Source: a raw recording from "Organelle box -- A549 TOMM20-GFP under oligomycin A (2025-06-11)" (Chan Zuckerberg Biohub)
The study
Live, uninfected A549 human lung adenocarcinoma cells, with TOMM20 (mitochondrial outer membrane) endogenously GFP-tagged, were given oligomycin A (0.5 or 5 uM), which blocks mitochondrial ATP synthase, or DMSO vehicle, 3 h or 21 h before the first frame. Each of the six conditions has one well with nine fields; fields may overlap and are not independent replicates.

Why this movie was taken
It is one field of well 02, given 0.5 uM oligomycin A 21 h before filming. It was not chosen for what it shows and may be uneventful. Top left: TOMM20-GFP, a maximum projection that may not span the cells' whole depth. Top right: brightfield, one plane. Bottom left: nuclear stain. Bottom right: merge, GFP green and nuclei magenta. Spinning-disk confocal, 0.349 µm per pixel. There are only three frames, at 21, 22 and 23 h after treatment, so cells can move, divide or detach unseen. Fluorescence is reduced in size, with fixed contrast and gamma 0.7; the brightest parts can saturate. Bleaching, drift and focus are uncorrected. There is no pre-treatment frame.

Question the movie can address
How do the mitochondria, nuclei and cells look at these three times, and does anything differ between frames?

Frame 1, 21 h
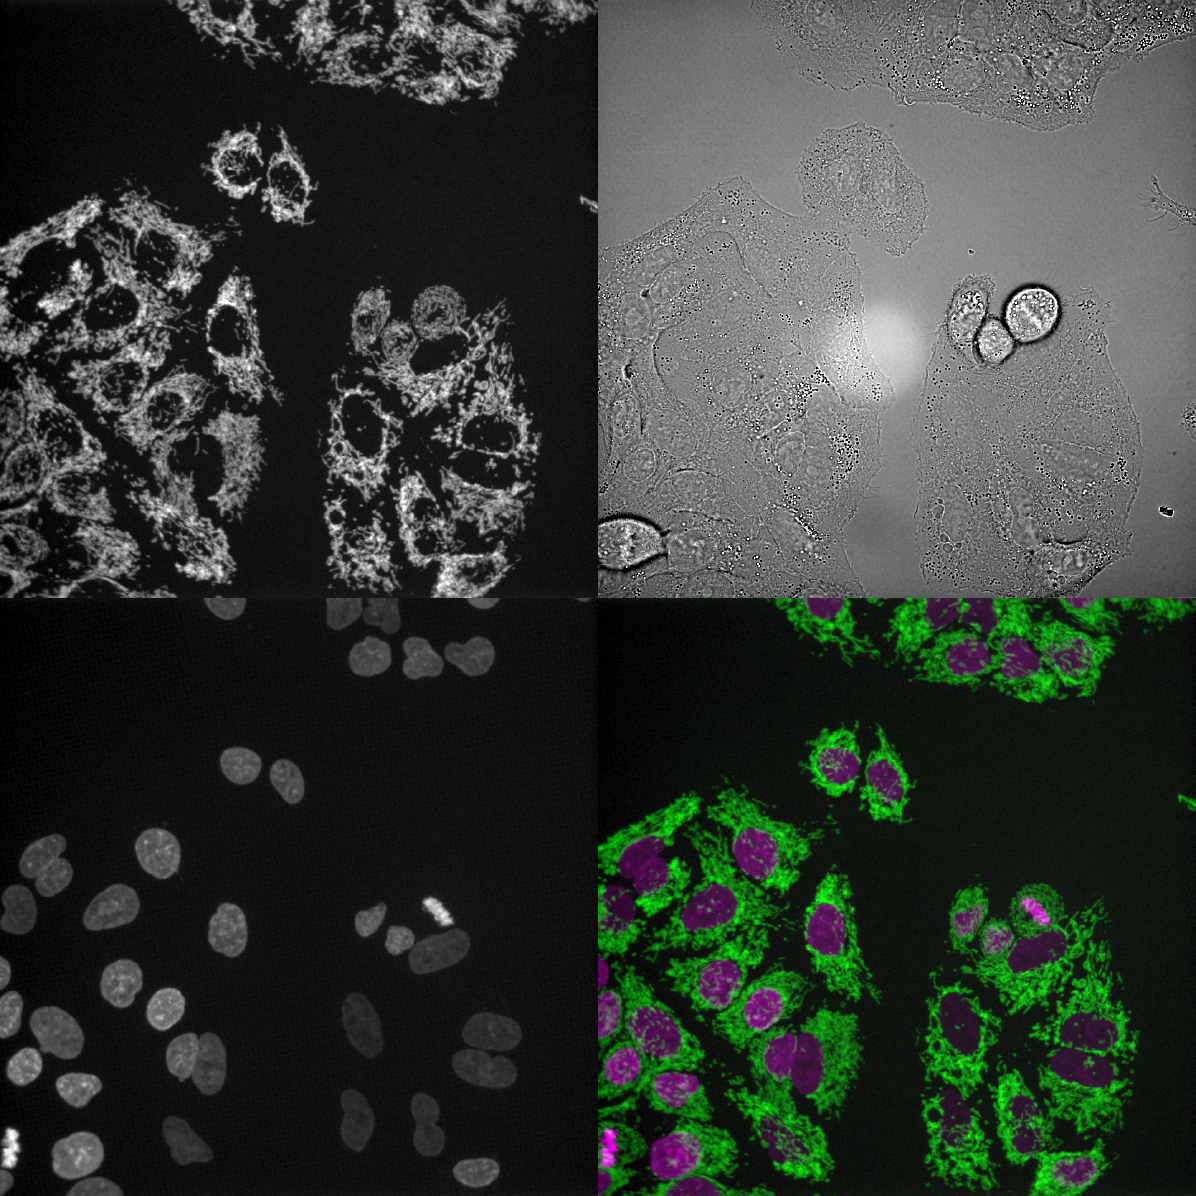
These A549 lung carcinoma cells carry GFP on TOMM20, an import receptor of the mitochondrial outer membrane, so the signal reports where mitochondria are and their shape, not their membrane potential or ATP output. Normally the respiratory chain pumps protons out of the matrix, and ATP synthase lets them back in to make ATP. Oligomycin blocks that return path, which in other cells slows respiration and tends to raise membrane potential [PMC11089353], and pushes ATP production toward glycolysis. It can also tip the fusion–fission balance toward fragments [PMC7914502].

After 21 h at 0.5 µM, the cells remain spread in thin, adherent islands, and their mitochondria form dense mats of short-to-medium tubules that surround the nuclei and thin out toward the cell edges. Wholesale fragmentation has not occurred: one field of vehicle-treated cells at the same hour looks about equally tubular. One cell low in the right island holds a ring-shaped mitochondrion or a ring of them, possibly around a vacuole. Some cells are in mitosis: a rounded cell on that island has its chromosomes aligned in a metaphase plate with mitochondria dispersed around it, and another mitotic cell sits at the left edge. Two small neighbours with compact nuclei may be recent daughters. Enough ATP evidently remained to round up and align chromosomes, probably from glycolysis, but a single time point cannot show whether these cells will finish dividing, and one field per condition cannot exclude subtler drug effects.

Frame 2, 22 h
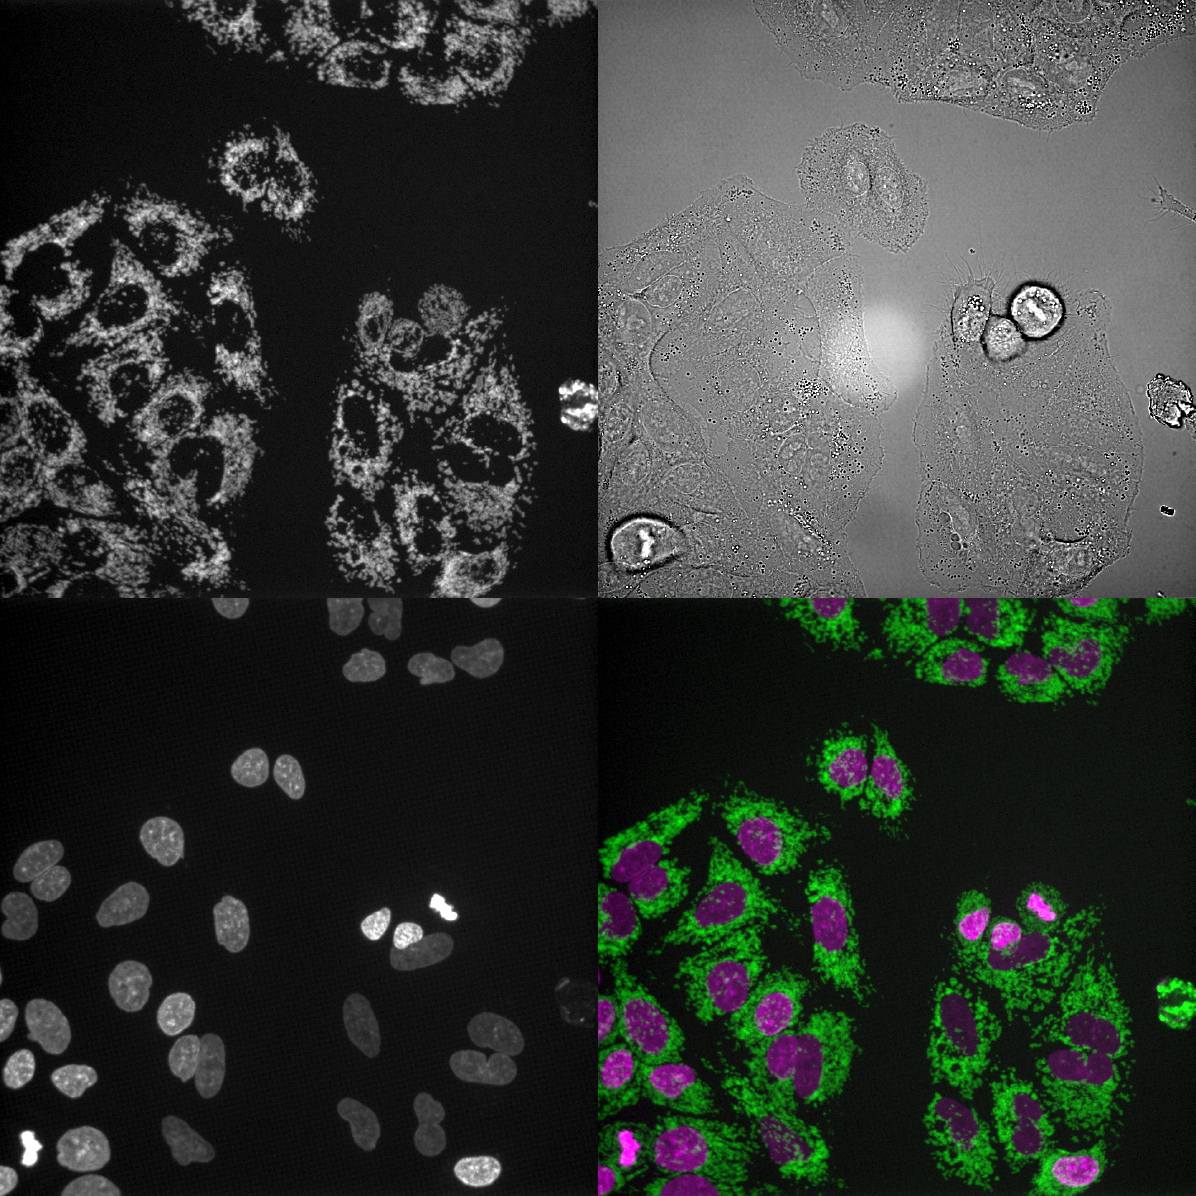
The mitochondrial network has broken up: cells in every island have lost many of the tubules seen an hour ago and now hold mostly short rods and dots. Fission outpacing fusion is the likely cause. In other cells oligomycin can trigger cleavage of the fusion protein OPA1, though in one epithelial line only when the cells relied on respiration rather than glycolysis [PMC4021475]. Such a synchronous shift after 21 h of drug fits poorly with the drug alone, and vehicle-treated A549 cells filmed the same way also lose tubules in their first hour, though less in the field treated for 21 h. Stress from imaging, the dye or the incubation therefore probably contributes, perhaps on cells the drug has sensitised.

Two rounded cells still hold metaphase plates. If they are the same cells, which their positions suggest, anaphase is probably delayed: a vehicle-treated cell with a plate at 21 h had become two spread daughters by 22 h. Nuclear stain has risen slightly in most nuclei but about threefold in the two small neighbours and in a cell at the lower margin of the right island, more than chromatin compaction alone would give since these nuclei have barely changed size; greater dye retention or uptake is likely. The plates have brightened too. One small neighbour has become more angular and the other has fine fibres beyond its edge, an early sign of retraction. A blebbed, intensely TOMM20-GFP-bright body with little nuclear stain has moved in at the right edge, probably a dying cell or its remnant.

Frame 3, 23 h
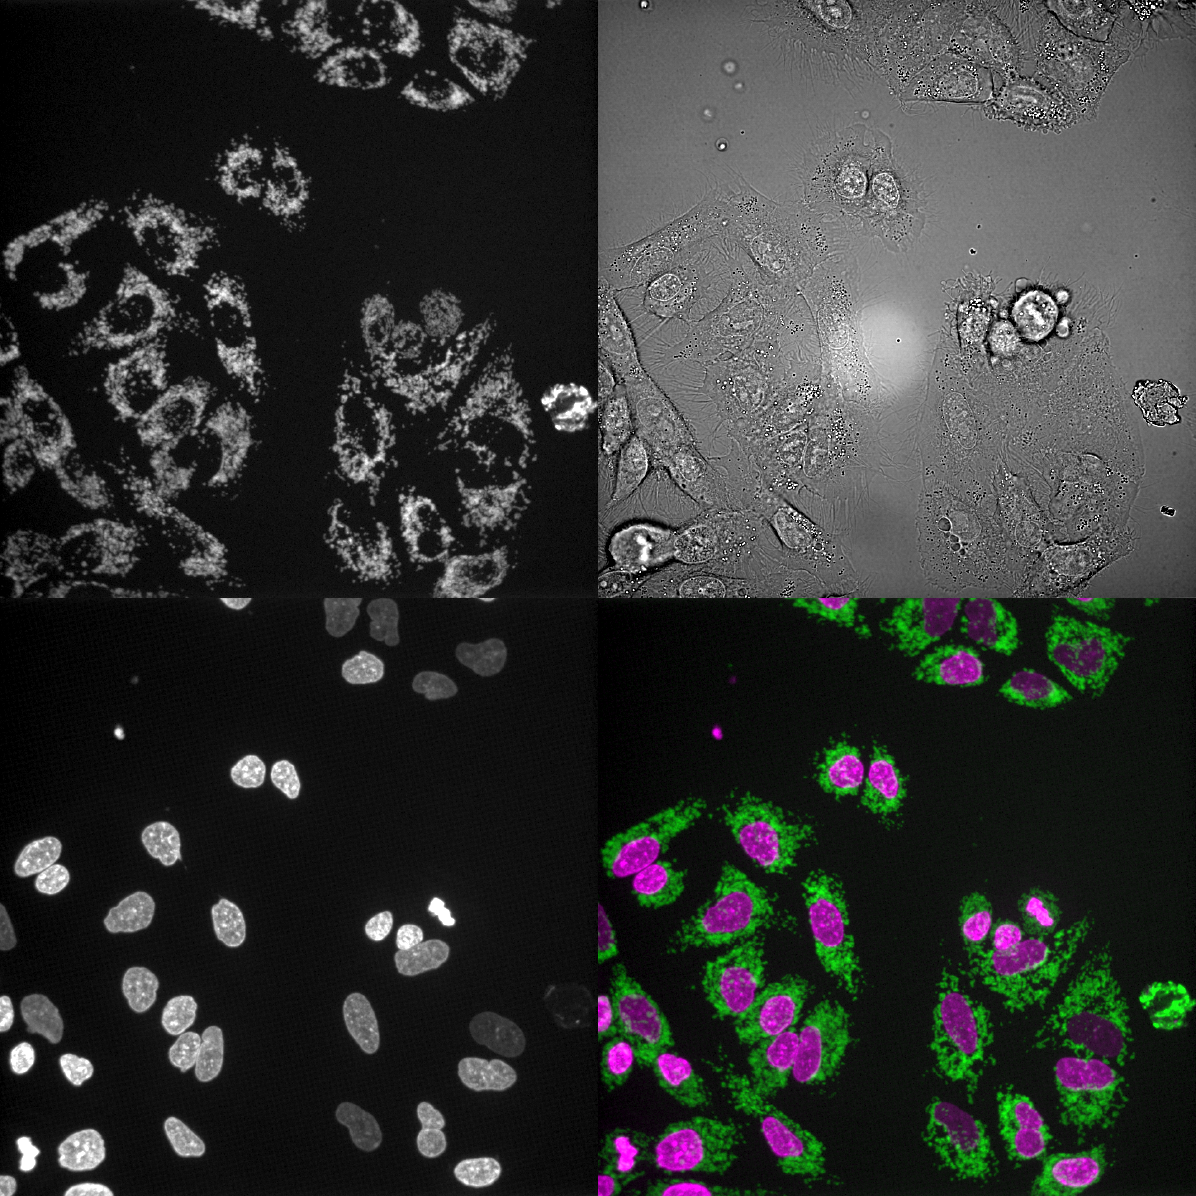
The cells are now pulling in from the substrate, so the stress reaches beyond the mitochondria. Most clearly in the left and upper islands and around the isolated pair, the thin lamellae have withdrawn, leaving fine retraction fibres still attached to the substrate, and several cell bodies look thicker. The right island keeps most of its outer margin, though cells inside it have drawn apart. The mitochondria remain short rods and dots but sit closer to the nuclei, probably drawn in with the cytoplasm. That they have not rejoined argues against focus alone explaining the earlier break-up. Vehicle-treated cells filmed after 3 h of treatment retract in their third frame too, so withdrawal by itself does not identify oligomycin as the cause.

Most nuclei stain more strongly, typically between two and three times their level at 21 h, and they cover about a fifth less area, while a few stay dim. Shrinkage on that scale would concentrate the dye only modestly, and the stain summed over each nucleus has about doubled, so compaction alone is an unlikely explanation; weaker ATP-dependent dye efflux, a leakier membrane or continued uptake could explain the uneven rise.

Both metaphase plates persist. If these are the same cells, two hours without anaphase makes mitotic arrest likely. The one on the right island is now ringed by large blebs, suggesting a failing cortex and perhaps early death, though its chromosomes remain condensed. Energy shortage and light stress both remain possible causes.

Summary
Mitochondria balance fusion against fission while the respiratory chain and ATP synthase supply ATP; oligomycin blocks the synthase, and other cells then lean on glycolysis. At 21 h, these A549 cells were well spread and TOMM20-GFP outlined dense tubular mats around the nuclei, much as in a vehicle field at the same hour, so long exposure to the drug had not by itself broken up the network. By 22 h, mitochondria in nearly all cells were short rods and dots, probably because fission had outpaced fusion. By 23 h, the fragments persisted nearer the nuclei, many cell margins had withdrawn leaving retraction fibres, most nuclei covered about a fifth less area, and their stain had typically risen two- to threefold, though a few stayed dim. Two rounded cells held condensed, plate-like chromosomes at all three times, and one had large blebs at 23 h. A blebbed, TOMM20-rich body with little nuclear stain, probably a dead cell or remnant, was in view from 22 h. Most other cells stayed attached, so the visible decline is stress without widespread death.

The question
The movie partly answers it. What differs between frames is clear: mitochondria change from tubules to fragments between 21 and 22 h, and cells retract and nuclear stain rises widely between 22 and 23 h. The return of focused cell detail without tubules makes focus an unlikely full explanation, though TOMM20 cannot report potential, respiration or ATP. The cause is not settled, but the controls narrow it. Vehicle cells filmed the same way also lose tubules over the two hours, and a vehicle field treated for 3 h also retracts and brightens in its nuclei by its third frame, so oligomycin is not required for this decline; light, dye, medium or incubation stress probably contributes. The vehicle field treated for 21 h changed less and more gradually, with almost no rise in nuclear stain, whereas the oligomycin fields examined, at both doses and including a second field of this well, fragmented abruptly and brightened about twofold or more. That fits drug-sensitised cells, but the two vehicle fields differ from each other, and with one well per condition well-to-well variation could do the same. Replicate wells, and wells imaged only once at 23 h, would separate these.

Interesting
First, chromosomes stay aligned in two rounded cells for two hours, suggesting a mitotic delay or arrest; in the vehicle well treated for 21 h, one cell with a plate at 21 h had become two daughters an hour later. I am fairly confident of the persistence, less so of identity across hourly gaps, and unsure of the cause, since three cells are no comparison of rates. Five-minute imaging with cyclin B1 and checkpoint reporters, at low light and with DMSO, would test it.

Second, nuclear stain rises unevenly: two small neighbours and one marginal cell brighten about threefold by 22 h and most others by 23 h, while a few stay dim. Because the summed stain about doubles, compaction cannot be the main cause; cells more likely differ in dye efflux, uptake or permeability. The pattern is clear, the mechanism a guess. An efflux inhibitor, a dead-cell dye and a histone reporter would separate these.

Third, several nuclei are bilobed or closely paired, some apparently within one mitochondrial mat. These could be binucleate cells from failed cytokinesis, or simply lobed nuclei and overlapping cells. Vehicle fields also contain lobed and paired nuclei, so the feature need not come from the drug. Confidence is low. Membrane and lamin labelling, with counts across replicate wells, would show whether oligomycin makes them commoner.

